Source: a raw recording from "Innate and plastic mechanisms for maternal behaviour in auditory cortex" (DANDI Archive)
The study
Pups away from the nest emit ultrasonic distress calls, and virgin female mice can learn to retrieve them while co-housed with a mother and litter. The authors image auditory cortex neurons in female mice during tones, pup calls and altered calls, and ask how much call sensitivity is innate and how pup experience and oxytocin affect it.

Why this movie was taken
It is one of many recordings, made at baseline in a pup-naive virgin before co-housing; this mouse was later co-housed and tested for retrieval every 12 hours. Pitch-shifted versions of one pup call were played (the session name suggests call 71b, listed as prototypical, shifted by 3, 6 and 9 semitones; this reading is unsure). Sound times are not stored. In vivo two-photon imaging of a calcium indicator (type not recorded) in excitatory neurons; a cell brightens as calcium rises with firing. One grey panel, about 3.9 frames per second, 59.14 s, raw frames 275-508 of 980. Running mean of 3 frames (0.8 s) and slight smoothing blur fast events; motion and bleaching are uncorrected. Fixed contrast; scale not recorded; the picture may be rotated or mirrored. It was not chosen for its content and may be uneventful.

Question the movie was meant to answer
Do excitatory neurons in a naive female's auditory cortex change activity while pitch-shifted pup calls are played, and if so, which cells and how?

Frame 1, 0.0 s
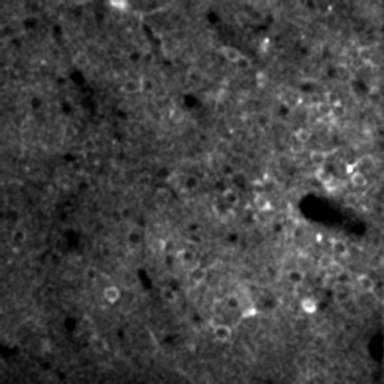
Excitatory neurons of the auditory cortex fill this field, embedded in neuropil, the mesh of dendrites, axons and synapses whose pooled calcium signal makes the grey haze between them. Many cell bodies appear as thin rings, because the indicator sits in the cytoplasm and is largely kept out of the nucleus. Blood vessels carry no indicator, so the large elongated void and probably many smaller ones are vessels; some small round gaps may be nuclei or unlabelled cells.

In auditory cortex, sound reaches these neurons through thalamic and local excitatory input, shaped by inhibition. Spiking opens voltage-gated calcium channels, and the indicator reports the calcium that enters, outlasting the spikes themselves. Cortical firing is typically sparse, so few cells may respond to any one call. The experiment asks whether a female without pup experience already has cells driven by a pup call, and how far its pitch can shift before they stop responding.

At this moment most cells are dim rings, consistent with low firing. A few somata and compact spots near the large vessel, and a strongly filled cell below it, are much brighter. They may be active, or may simply hold more indicator or be unhealthy; only change over time can tell.

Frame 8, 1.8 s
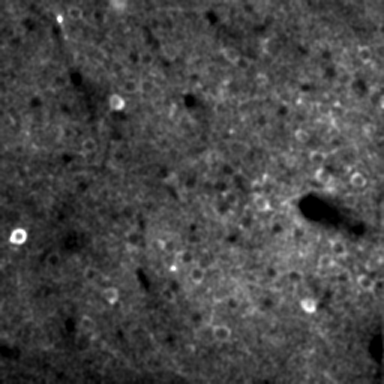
Two neurons begin firing together, and the neuropil around them brightens, while an earlier set of active structures falls quiet. The ring-shaped cell at the field's edge, far from the large vessel, was barely visible at first; its cytoplasm brightens at 1.5 s and is intense by 1.8 s, while its nucleus stays dark. A second soma, beside a small dark gap, rises in the same frames, with no delay that averaging would let us resolve. A burst of spikes opening calcium channels would explain such steep rises. Two compact spots also light up, probably dendrites or other processes crossing the plane.

Meanwhile, several bright spots around the large vessel and a wedge-shaped structure below it fade, mostly by 1.0-1.5 s. So these were active earlier, their calcium probably now being pumped out. The strongly filled cell holds steady, favouring high indicator content or poor health over a brief response.

Few cell bodies brighten, but the haze between them starts to rise too, so synaptic input or distant firing probably reaches more tissue than the bright cells show. Without sound times, a call response and spontaneous firing look alike.

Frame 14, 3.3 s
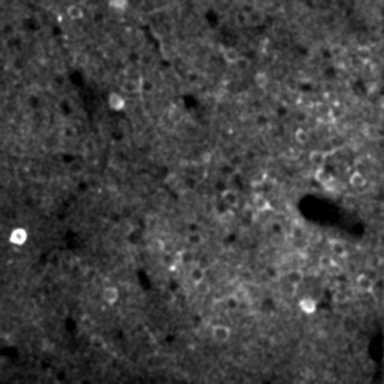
The two neurons reach a peak and start to recover as part of a brief, field-wide activation. The neuropil brightens by about 9% at 2.0-2.3 s and is nearly back by 3.3 s, most strongly in the half of the field away from the large vessel. Because this haze pools axons, dendrites and synapses from many cells, the rise points to a shared volley of input; in visual cortex such neuropil responses are more reliable than those of single cell bodies (PMC5519560).

Against that background few cell bodies fire strongly. The edge cell keeps brightening until about 2.6 s, its dark nucleus nearly lost in glare, and the nuclear gap is just returning at 3.3 s. The second soma peaks around 2.3-2.6 s and fades, while a thin process from it brightens over the same period, consistent with spikes spreading into a dendrite, or possibly its axon. A ring-shaped neuron near the compact spot at the field's margin peaks later, at 2.8 s. Small spots flash and vanish; some last only three frames, so averaging may have stretched a single-frame event. Bright cells are sparse, but the input is not.

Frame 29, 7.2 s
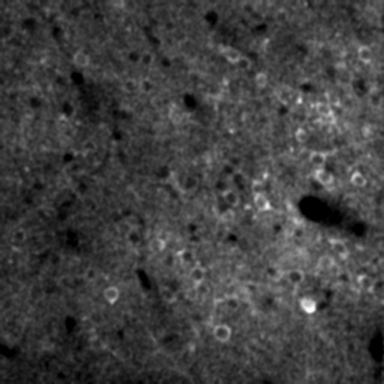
The earlier firing episode ends and the network returns to a quiet state. In the edge cell, calcium falls steeply between 3.3 and 4.1 s, then more slowly, leaving only a faint ring by about 5.9 s. That fits spiking having stopped while pumps, exchangers and buffers clear calcium and the indicator releases it. Full recovery argues against overfilling or damage, unlike the strongly filled cell, which stays bright.

The second soma is faint by 4.1 s and lost in the background by about 5 s, and the compact spots that had lit up go too. The neuropil is already back at its resting level by 3.6 s, so the whole volley ended together, and the slow tail in the edge cell mostly reflects its larger calcium load and the indicator's release.

The wedge-shaped structure below the vessel, bright at the start, brightens again around 4.6-5.1 s and fades by 5.9 s, probably a dendrite active twice on a schedule of its own. Neither of the two neurons fires visibly again in this interval; any further sounds here did not drive them.

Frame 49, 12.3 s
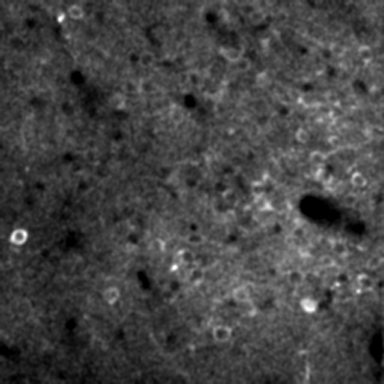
After several seconds with only brief, isolated activity, the earlier active group fires again. The edge cell is still a faint ring at 11.5 s, yet by 12.3 s its cytoplasm is intense around a dark nucleus. So strong a rise in a cell already in view points to a new burst of spikes and calcium entry.

The compact spot at the field's margin lights up about one frame before it, then its neighbouring ring-shaped neuron, and the compact spot beside a ring below the vessel, also active in the first episode, rises in the same step. The neuropil begins to brighten across the field with them, as it did before. Repeated co-activation about 10 s apart, with the surrounding neuropil taking part, suggests a shared volley of input, perhaps a recurring call, but spontaneous network events could do this.

Before this, a ring beside the large vessel brightens at 10.5-11.0 s and fades, and an oval structure, probably a soma, appears only at 11.5 s. Most cell bodies stay dim.

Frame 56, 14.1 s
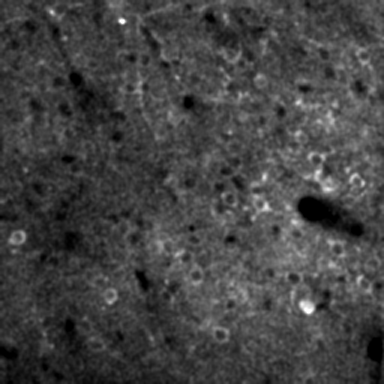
The second episode peaks and then winds down, and the second neuron joins before it does. The edge cell's calcium rises until about 12.5-12.8 s, then falls steadily until only a modest ring remains at 14.1 s, as expected when a burst ends and extrusion outpaces entry. The soma beside the small dark gap, in the same place as the second neuron of the first episode, starts to rise at 12.0-12.3 s, about 0.2 s behind the edge cell, peaks at 12.8-13.1 s and is nearly gone by 13.8 s. So both neurons have fired together twice.

The neuropil peaks with them, about 6% up at 12.8 s, again most strongly far from the large vessel. That makes a shared volley of input more likely than chance coincidence of two cells, although a recurring call and a spontaneous network event still look alike.

The compact spot beside the ring below the vessel fades by 13.8 s. A different spot near the field's margin appears at 12.8 s and persists, perhaps a dendrite activated later. Other rings and thin processes sharpen as the plane shifts slightly.

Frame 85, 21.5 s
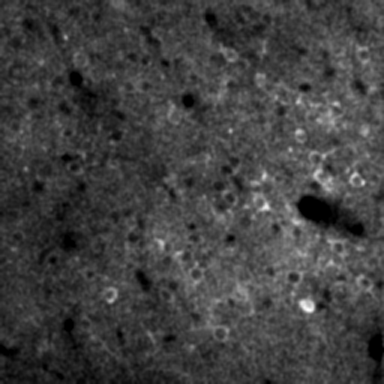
Activity passes from the edge cell to structures around the large vessel, which fire in separate bursts while most cell bodies stay quiet. By 14.6 s, about 2 s after the edge cell's peak, a branched structure beside a ring-shaped neuron above the vessel is intense, with a thin arching process; compact spots below the vessel and at its narrow end brighten with it. The neighbouring rings hold steady, so calcium entry explains this better than a focus shift. The branching suggests a dendrite, perhaps of a neuron outside this plane; the adjacent soma does not brighten with it.

All three dim until about 17.7 s, rise together again to a second peak at 18.4 s, and are down by 19.5-20.0 s; the branch makes a smaller third rise at 20.7 s. Such synchronous re-brightening points to repeated spike bursts rather than slow clearance. At 19.2-20.0 s two other spots below the vessel flash as a pair, so yet another set is active. The wedge-shaped structure flashes at 17.9 s.

The neuropil stays near its resting level, so this activity is local, unlike the edge cell's episodes. At the start the same group was fading before the edge cell fired, so the order is not fixed.

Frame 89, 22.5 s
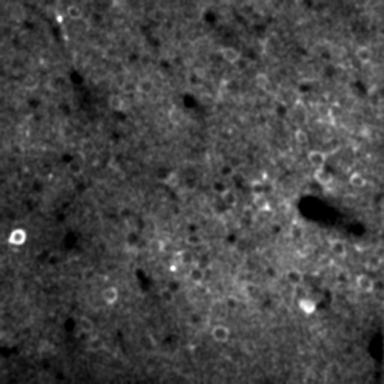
The edge cell fires for a third time, about 10 s after its second burst, and much of its earlier group joins it. Its cytoplasm is still a faint ring at 21.8 s, then brightens from 22.0 s to intense by 22.5 s around a dark nucleus, so spikes are again driving calcium entry. Averaging alone could turn one abrupt jump into this three-frame climb. The compact margin spot and the spot beside the ring below the vessel rise in step with it from 22.0 s. The margin ring is just emerging; the second soma has not clearly joined.

The neuropil brightens across the field at the same time, about 6% by 22.5 s, so input reaches many cells even though few of them fire strongly. Three recruitments at nearly equal intervals, each with this diffuse rise, strengthen the case for shared, regularly timed input. A repeated call is now more plausible, but three events cannot exclude a slow spontaneous rhythm or identify which pitch matters. The structures around the large vessel do not brighten together, supporting a separately driven group.

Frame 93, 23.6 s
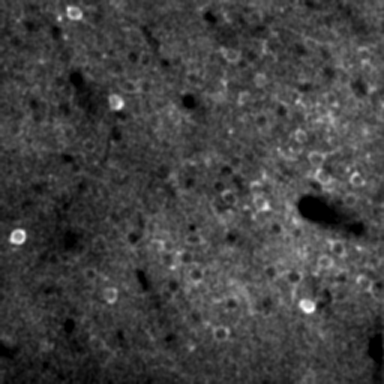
The third episode spreads from the edge cell and compact spots to two more neurons, then begins to wane where it started. The edge cell's calcium peaks around 22.8-23.0 s and eases by 23.6 s, as both compact spots fade and the neuropil drops back to its resting level. The soma beside the small dark gap, the second neuron, brightens from 22.8 s, peaks near 23.3 s and stays strong to 23.6 s, so it did join, about half a second behind the edge cell. The margin ring also climbs from 22.8 s and is bright by 23.6 s while the spot next to it declines.

The second soma's lag has grown from none that could be resolved in the first episode to about 0.2 s in the second and 0.5 s now. A fixed relay between the two cells would not vary so much; different parts of a call, or a different call each time, could drive them, though averaging and the edge cell's saturated brightness limit the comparison. Other rings and thin processes appear as the plane shifts, so focus may exaggerate the margin ring's gain. Few cell bodies join.

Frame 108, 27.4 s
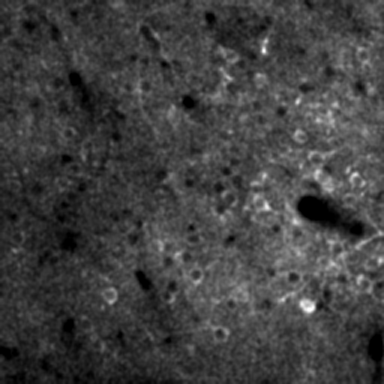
The third episode ends, and the network goes quiet before a different set of processes lights up. Calcium in the edge cell drops sharply between 23.6 and 24.1 s, leaving a faint ring from 24.8 s, as expected when spiking stops and calcium is cleared. The second soma dims in step and is lost in the background by 24.8 s, as are the margin ring and its spot. Focus drift may steepen these losses, but they involve the same cells that recovered after earlier episodes.

By 27.4 s, a compact spot far above the large vessel, a thin process running from the vessel's narrow end to the field margin, and a short process beside the strongly filled cell stand out. They are probably active dendrites or axons, though a plane shift could reveal some of them. Because the edge cell's group stays dim, they probably receive a separate input. The short process lies closer to the strongly filled cell than the wedge seen at 17.9 s, so it is a different structure, and the set does not clearly repeat the earlier vessel-side pattern.

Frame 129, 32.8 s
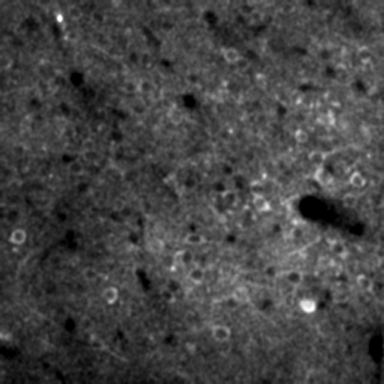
The vessel-side group fires again and recovers, then the edge cell begins a fourth episode. By 28.2 s the branched process beside the ring-shaped neuron above the large vessel is intense, as are the compact spots below the vessel and at its narrow end. The ring itself changes little, so calcium entering a dendrite, probably of another neuron, remains the likeliest explanation. The branch and lower spot are still bright at 29.2 s but largely gone by 30.2 s. Just before, at 27.6-27.9 s, long fibres far from the vessel light up and converge on a body at the field's margin, probably one neuron's dendrites, although a brief plane shift may help expose them.

The margin spot lights up at 32.5 s, and by 32.8 s the edge cell's cytoplasm is distinctly brighter, about 10 s after its third onset, while the neuropil again brightens across the field. This strengthens the case for regularly timed input. The vessel-side group comes about 5 s after the edge cell's last peak this time, against about 2 s before, and without any neuropil rise, favouring a separate drive. Neither pattern identifies a call or pitch.

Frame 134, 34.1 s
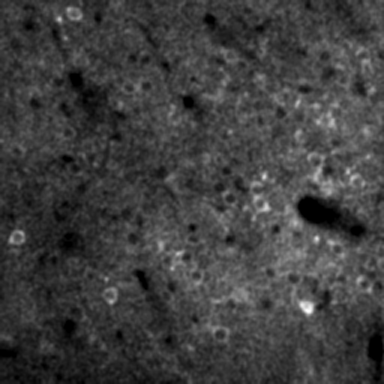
The fourth episode runs its course, recruiting the same core group before calcium clears. In the edge cell, calcium climbs to a peak at 33.3 s, clearly lower than in the first three episodes, eases at 33.8 s and leaves a modest ring at 34.1 s, so its burst has probably ended and extrusion now dominates. The margin spot is already intense at the start and stays bright until 33.8 s. The margin ring appears at 33.0 s, peaks around 33.5 s and remains visible after that spot fades, repeating its lag in the third episode. The second soma joins only weakly, with a small rise peaking at 33.5 s, about a third of its last one.

The spot beside the ring below the vessel is as strong as before at 33.0-33.5 s, and the neuropil rises about 8%, so the input itself has not weakened. The two somata respond less while the margin ring gives its largest rise, which fits a different sound exciting a different mix of cells better than general fatigue, though focus could alter single cells. By 34.1 s the compact spot below the vessel is already returning. The recurring burst still fits regularly timed input, without identifying a call.

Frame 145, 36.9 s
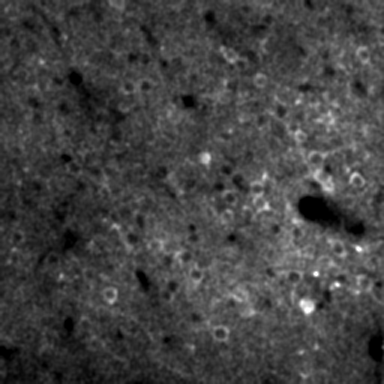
The fourth edge-cell episode ends as the vessel-side group fires briefly, and activity then scatters into other structures. The edge cell's calcium drops to a faint ring by 34.6-35.1 s, and the margin ring is lost by about 34.8 s.

The spot below the large vessel and the branched process above it are bright together at 34.3-34.8 s, with a faint spot at the narrow end, and all are back down by 35.3 s, while the neighbouring ring changes little. This is a short, partial return of the vessel-side group, about 1.5 s after the edge cell's peak. The wedge-shaped structure below the vessel is bright again at 35.1-35.3 s. At 35.8 s the long fibres seen at 27.9 s reappear far from the vessel as the body they converge on brightens, so they are probably its dendrites carrying a brief calcium rise, though a plane shift could help.

By 36.9 s, a compact, filled body in mid-field, probably a soma cut off-centre, has brightened abruptly, and spots light up below the vessel, two of them the pair that flashed at 19.2-20.0 s. The neuropil rises slightly with them, only about 7 s after the early part of this episode had ended for the edge cell's group last time, so smaller population events also occur off the 10 s beat.

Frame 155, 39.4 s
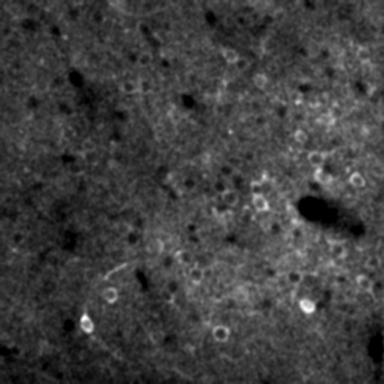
The scattered group falls quiet, and one neuron then fires strongly along with its processes. Calcium in the compact mid-field body stays high until 37.6 s and is mostly cleared by 38.1 s, as are the spots below the vessel; a small branched process, probably a dendrite, peaks at 37.4 s and fades with them.

A soma beside another small dark gap, indistinct at 38.7 s, appears at 38.9 s and is intense by 39.4 s. A curved process lights up in step and lines up with its tapered pole, while a fainter one leaves the opposite side. They probably belong to this cell, dipping out of the plane between visible stretches, with spikes spreading into them and opening calcium channels. The ring-shaped neuron they pass holds steady, arguing against focus alone.

This is not the second neuron, which lies more than half the field away and stays dark here. The new cell was silent in all four edge-cell episodes, and the neuropil does not rise with it, so its burst is isolated: probably spontaneous, or driven by an input that few neighbours share.

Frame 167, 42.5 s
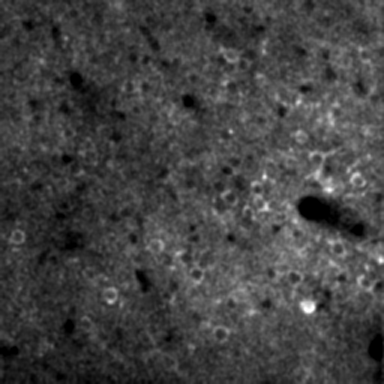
The isolated burst in the soma beside the dark gap ends, and the edge cell's group then begins a fifth episode. Calcium in that soma falls smoothly from 39.4 s, halving in about half a second, and is near its resting level by 41.0 s; its thin curved process is lost sooner, by 39.9 s. Extrusion can explain this, since a thin process has more membrane for its volume. Long fibres reappear faintly far from the vessel at 40.5-41.0 s, where the branching neuron's dendrites lie, but the tissue also shifts slightly then, so weak activity and a plane shift are both possible.

From 41.0 s, a patch between the branched process and the large vessel brightens and stays up through 42.5 s. It may be a soma or thick dendrite of the vessel-side group, but the branch and lower spot stay dim, so the group as a whole has not returned.

By 42.5 s the edge cell's ring has emerged and the spot beside the ring below the vessel is rising, about 10 s after the last onset, while the usual margin spot is still dim. The bright spot at the margin now lies on the vessel's side of the field and is a different structure. Regularly timed input still fits, but no call or pitch can be assigned.

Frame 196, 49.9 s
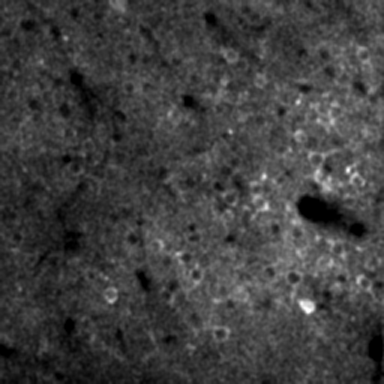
The fifth episode recruits a different mix of cells from the same timed volley, and a separate branching neuron lights up later. The edge cell peaks weakly at 43.0-43.3 s, is a modest ring at 43.8 s and is nearly lost by 46.1 s; the margin spot and margin ring barely rise, and the second soma hardly responds. Yet the neuropil brightens about 8%, as much as before, and the spot beside the ring below the vessel is nearly as strong as ever. Three other spots far from the vessel flash with it at 43.0-44.0 s and are gone by 45.1 s; two of them also lit briefly in the first episode. So the input did not fade; a different sound probably excited a different subset, though adaptation or focus may have lowered the edge cell.

The patch above the large vessel stays bright until 47.4 s, then declines. The branch, the lower spot and the narrow-end spot fire together at 45.6-45.8 s, about 2.5 s after the edge cell's peak, and again near 49 s: the vessel-side group, active twice.

At 47.1-47.4 s, long branches converge on a bright body at the far margin, probably dendrites invaded by its spikes. They vanish by 48.6 s, but the body stays raised while rings elsewhere hold steady.

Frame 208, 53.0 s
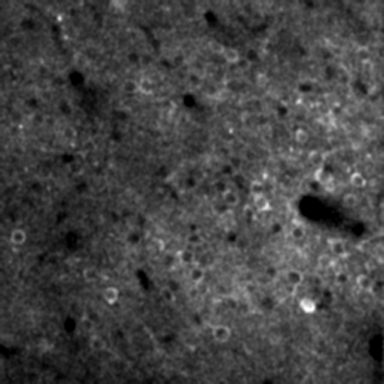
The edge cell's group begins a sixth episode, after the branching neuron and a separate process have fired and recovered. By 53.0 s the edge cell's cytoplasm, barely visible at 52.5 s, forms a clear ring around its dark nucleus, again about 10 s after the previous onset, and the margin spot, nearly silent last time, is already bright. The timing has survived the changed fifth episode, so regularly timed input still fits best, though no call or pitch can be assigned. The second neuron also starts to brighten slightly; its rejoining is still tentative.

Earlier, a compact spot with a short tail, far from the large vessel, is intense at 50.4-50.9 s and fades through 52.5 s; it is the one that flashed with the fifth episode, now active off the beat. Its gradual fall fits calcium clearance. The branching neuron's long fibres are visible again at 50.2-50.7 s in their usual places and fade by 50.9 s as the body they converge on peaks, so they probably carry its spikes rather than a mere plane shift. The vessel-side branch also falls quiet, while most cell bodies stay dim.

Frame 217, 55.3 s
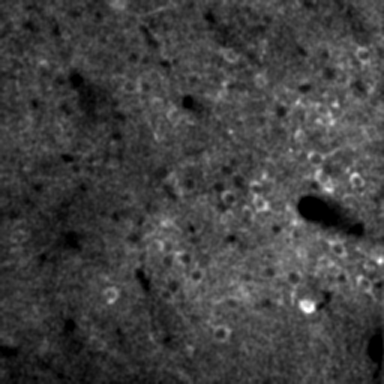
The sixth episode recruits most of the familiar group, then ends. Calcium in the edge cell keeps rising to a bright ring at 53.8 s, drops by 54.3 s and is nearly lost by 55.3 s, as expected when a burst stops and extrusion takes over. The margin spot is bright until 53.8 s, when its neighbouring ring appears and outlasts it, repeating their lag. The spot beside the ring below the vessel flashes at 53.3-53.8 s. The second neuron brightens clearly at 53.3-53.8 s, with no resolvable delay behind the edge cell, and is gone by 54.3 s. The neuropil again rises across the field, by about 8% at 53.3-53.5 s.

The edge cell is only slightly stronger than in the fifth episode and about half as strong as in the first three, so adaptation or drift in that cell remains possible. The margin spot and second neuron recover much more, which steady adaptation of the whole group would not produce; a different sound or changing cortical state could.

By 55.3 s the patch above the large vessel is brighter and a spot at the margin on the vessel's side is intense. The vessel-side branch is still dim, so its group has not yet returned.

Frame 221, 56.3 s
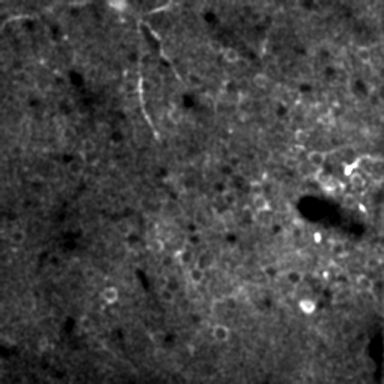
The vessel-side group fires strongly, about 3 s after the edge cell's sixth onset, and the branching neuron becomes active as well. The branched process above the large vessel and the compact spot below it emerge at 55.8 s. Both are intense by 56.1 s, along with its arching extension and spots near the vessel's narrow end and farther below. The group last fired near 45.7 and 49 s, so it keeps no fixed period, though in several rounds it has followed the edge cell's peak by 1-3 s. That could be a late response to the same sound, or chance. The margin spot on the vessel's side fades as these rise, so it is not part of the group.

Far from the vessel, long fibres are faint at 55.6 s and strengthen through 56.3 s, as the body at the margin brightens. Their repeated appearance with that body suggests one neuron's dendrites, probably filling with calcium as spikes invade them. A plane shift may also contribute, since the ring beside the branched process dims and others vanish. The edge cell stays faint and the neuropil hardly rises, so these bursts are local.

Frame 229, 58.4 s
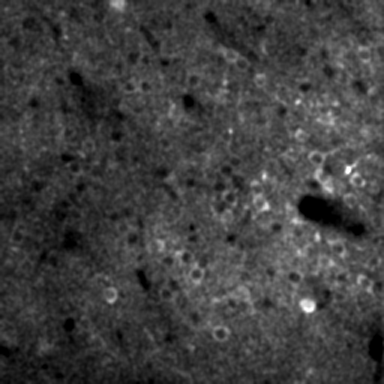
The vessel-side group ends its episode over about two seconds, and the branching neuron falls quiet before it. That neuron's long fibres hold until 56.6 s, weaken by 57.1 s and are gone by 57.3 s, while the body at the margin dims but stays raised. Thin dendrites can clear calcium faster than a soma because they have more membrane for their volume, but so abrupt a loss probably also includes a plane shift.

Around the large vessel, the branched process, the spot below it and the spot near its narrow end dip together at 57.1 s and recover by 57.6 s. A second burst from shared input could do this, but nearby rings sharpen during the dip, so focus may be responsible. By 58.4 s the arching extension is lost, the lower spot is faint and only the branch's core stays bright, as expected once clearance dominates.

No new edge-cell burst is visible, consistent with its roughly 10 s interval and with separate drives. Without sound times, neither pattern can be assigned to a call or pitch.

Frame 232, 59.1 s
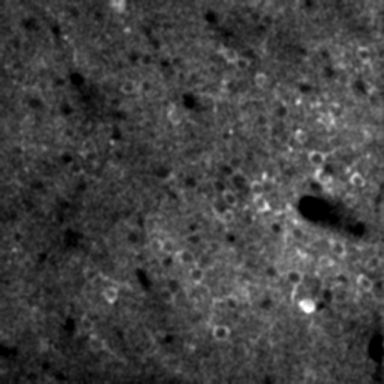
The vessel-side episode finishes: the last calcium in the branched process above the large vessel clears. Its core is bright at 58.4 s, shrinks through 58.6 and 58.9 s and is nearly gone by 59.1 s, while the spot below the vessel disappears too. The ring beside the branch stays sharp, so extrusion after firing stops explains this better than focus alone.

A thin process meanwhile emerges, running from a ring-shaped neuron toward the strongly filled cell, and is distinct by 58.9 s. It is probably that neuron's dendrite. Because its ring sharpens too and fine processes appear far away, a small plane shift may have exposed it, so I would not call it firing.

The movie therefore shows few strongly active cells riding on a broad input in a naive female: the neuropil brightens across the field about every 10 s with the edge cell's group, while the vessel-side group fires on an irregular schedule of its own. So regular a volley is most easily explained by timed sound, but without sound times no response can be tied to a particular call or pitch.

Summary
Few cell bodies fire strongly here: spikes admit calcium, the indicator brightens, and clearance dims the cell over one to a few seconds. Most cell bodies remain dim rings, but the neuropil between them is broadly engaged.

The neuropil brightened by about 6-9% across the field six times, peaking near 2.3, 12.8, 22.8, 33.0, 43.0 and 53.5 s. An edge-cell group fired with each rise: the edge cell, a margin spot, the ring beside that spot, and a spot beside a ring below the vessel. A second soma joined in the first three episodes and the sixth, weakly in the fourth, and hardly in the fifth. The edge cell weakened from the fourth episode and recovered little, while the spot below the vessel and the neuropil stayed strong and other spots joined the fifth episode. A different neuron, far from the second soma, fired alone at 38.9-39.4 s.

Processes around the large vessel were bright at 0 s and fired again near 15, 18, 28, 35, 46, 49 and 56-58 s. A branching neuron at the margin lit its dendrites near 28, 36, 47, 50 and 56 s. Neither kept the 10 s beat.

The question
Yes for change in activity, and probably for sound as its cause. The edge cell changes most (its bright ring at 14.1 and 32.8 s is nearly lost at 49.9 and 59.1 s, with steep rises near 1.5, 12.3 and 22.0 s), with the second soma and the margin and below-vessel structures; the vessel-side processes change too (bright at 0.0 s, gone at 59.1 s) but off the beat. The changes are brief bursts followed by recovery, in a minority of cells, over a field-wide neuropil rise.

The beat is 40 raw frames (10.2 s), and the neuropil peaks at the same place in the 40-frame count, within a frame, in another recording of this mouse and in recordings of two other naive females. A spontaneous rhythm would not share that phase between animals, so the experiment's timing, most likely its sounds, drives it. Which pitch each volley carried, and whether any cell prefers one, cannot be read without the sound log.

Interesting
1. The recruited subset changes between volleys of similar neuropil strength: the fifth nearly lacks the second soma and margin spot but gains three other spots, two of which also lit in the first. Pitch preference could explain this. The change in membership is clear; its cause is a guess, since adaptation, cortical state or focus could contribute. Sorting responses by the logged pitch over many repeats would test it.

2. In the other recording of this mouse, made with unshifted prototypical calls, the same edge cell is visible as a ring but stays dim for a whole minute. It may prefer the shifted call, or differ between sessions or slightly different depths. The silence is clear; the preference is a guess. Interleaving both sounds in one session would decide.

3. The vessel-side branch and the spots around it rise and fall together while nearby rings change little, often 1-3 s after an edge-cell peak. They could be parts of one neuron's dendrites, or separate neurons sharing input. Co-activation is fairly sure; common origin and any link to the sound are guesses. Volumetric imaging, tracing and logged sounds would test both.

